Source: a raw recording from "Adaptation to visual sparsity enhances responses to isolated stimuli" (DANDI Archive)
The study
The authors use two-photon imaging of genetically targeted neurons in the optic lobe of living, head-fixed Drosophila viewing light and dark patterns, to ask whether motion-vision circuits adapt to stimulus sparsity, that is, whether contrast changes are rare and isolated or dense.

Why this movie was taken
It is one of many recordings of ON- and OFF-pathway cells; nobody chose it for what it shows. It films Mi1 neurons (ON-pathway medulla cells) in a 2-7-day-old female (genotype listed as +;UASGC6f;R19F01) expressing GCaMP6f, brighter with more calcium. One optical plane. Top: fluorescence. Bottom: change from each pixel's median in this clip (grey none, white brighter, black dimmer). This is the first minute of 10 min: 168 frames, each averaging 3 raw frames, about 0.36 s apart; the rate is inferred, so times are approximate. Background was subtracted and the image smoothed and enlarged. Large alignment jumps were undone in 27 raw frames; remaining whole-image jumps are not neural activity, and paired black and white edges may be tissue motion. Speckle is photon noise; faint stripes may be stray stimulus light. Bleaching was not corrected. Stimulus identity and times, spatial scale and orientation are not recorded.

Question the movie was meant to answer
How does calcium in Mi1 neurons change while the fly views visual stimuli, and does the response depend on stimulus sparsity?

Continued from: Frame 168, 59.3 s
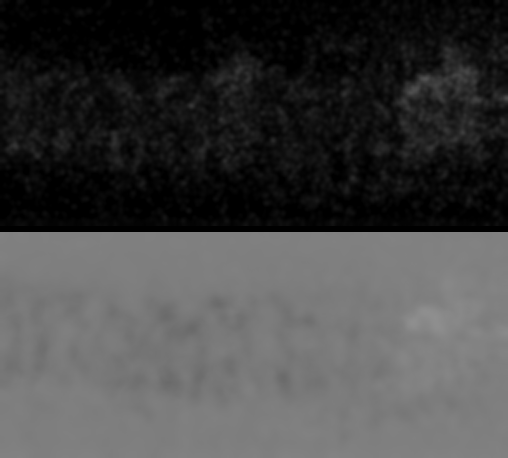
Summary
Mi1 neurons carry brightness increases through the medulla, one cell per column. In other work, light silences L1, lifting its glutamatergic inhibition so Mi1 depolarizes and takes up calcium; GABA receptors contribute too (PMC6845231). Here Mi1 calcium rose across the whole band every 2 s from 3.6 to 15.6 s, all columns peaking together. Each rise filled arbors at both margins and usually the neurites beyond, then largely cleared within about a second. The cells then mostly rested until 22.7 s. Longer, irregularly spaced episodes followed: about 23.8-27.0, 35.5-38.0, 44.4-46.9 and 52.2-56.8 s, each with two peaks. Within three of them a peak passed along the row of columns, twice toward the less responsive end (37.3-38.0 and 44.7-45.8 s) and once away from it (54.7-56.1 s). Most columns were resting by 58.2 s. A second Mi1 fly, filmed from the start of its recording, rose at nearly the same times, peaking in the same frames for the whole early series, and showed the same sweeps and one reversal. The main events are therefore stimulus-driven, not focus shifts or this fly's internal state. Probably large-area brightening drove the early series and moving patterns the sweeps.

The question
The movie answers partly. It shows how Mi1 calcium changes: brief, repeated, synchronous rises (3.6-15.6 s), then longer episodes with spatial order (23.8-56.8 s), each followed by clearance. It does not answer whether the response depends on sparsity, because no frame can be assigned to a sparse or dense stimulus. The seven early rises were equal in size within about a tenth, measured from the trough before each, so adaptation to repetition at this 2 s spacing was not evident, though 0.36 s sampling could miss true peaks. The roughly twofold larger rise after 23.8 s would suit recovery from adaptation, but stronger or longer light would look the same. Stimulus records and matched contrast steps in sparse and dense scenes are needed.

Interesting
1. Mi1 calcium peaks travel along the columns in both directions at the same speed, about half of the imaged row per second (44.7-45.8 s; reversed at 54.7-56.1 s); the 37.3-38.0 s sweep is about twice as fast. Bright edges crossing neighbouring receptive fields would do this, and an edge oblique to the imaged row would seem faster. I am confident of the order and that the stimulus causes it, less of the pattern. Map receptive fields and sweep edges in several directions.

2. Mi1 neurons stay loaded for at least three seconds (23.8-27.0 s), then clear with a time constant near 0.7 s, against 0.4-0.5 s after brief rises. Lingering drive, slower extrusion of a larger load or indicator kinetics could each explain this. The difference is modest, and columns ending at different times may exaggerate it. Compare flash durations with voltage imaging.

3. Single columns glow while the rest are quiet. A patch at the less responsive end brightens before three of the four long episodes (from about 20.9, 32.7 and 51.1 s) and again from 58.2 s, and a central column stays raised in every pause after 16.7 s but not before. The second fly also lights isolated columns in some of the same pauses, without a matching tissue shift, so weak local input is plausible, but here the end patch often accompanies slight tissue drift. My confidence is low; fast volumetric imaging with a static marker would separate local calcium from focus.

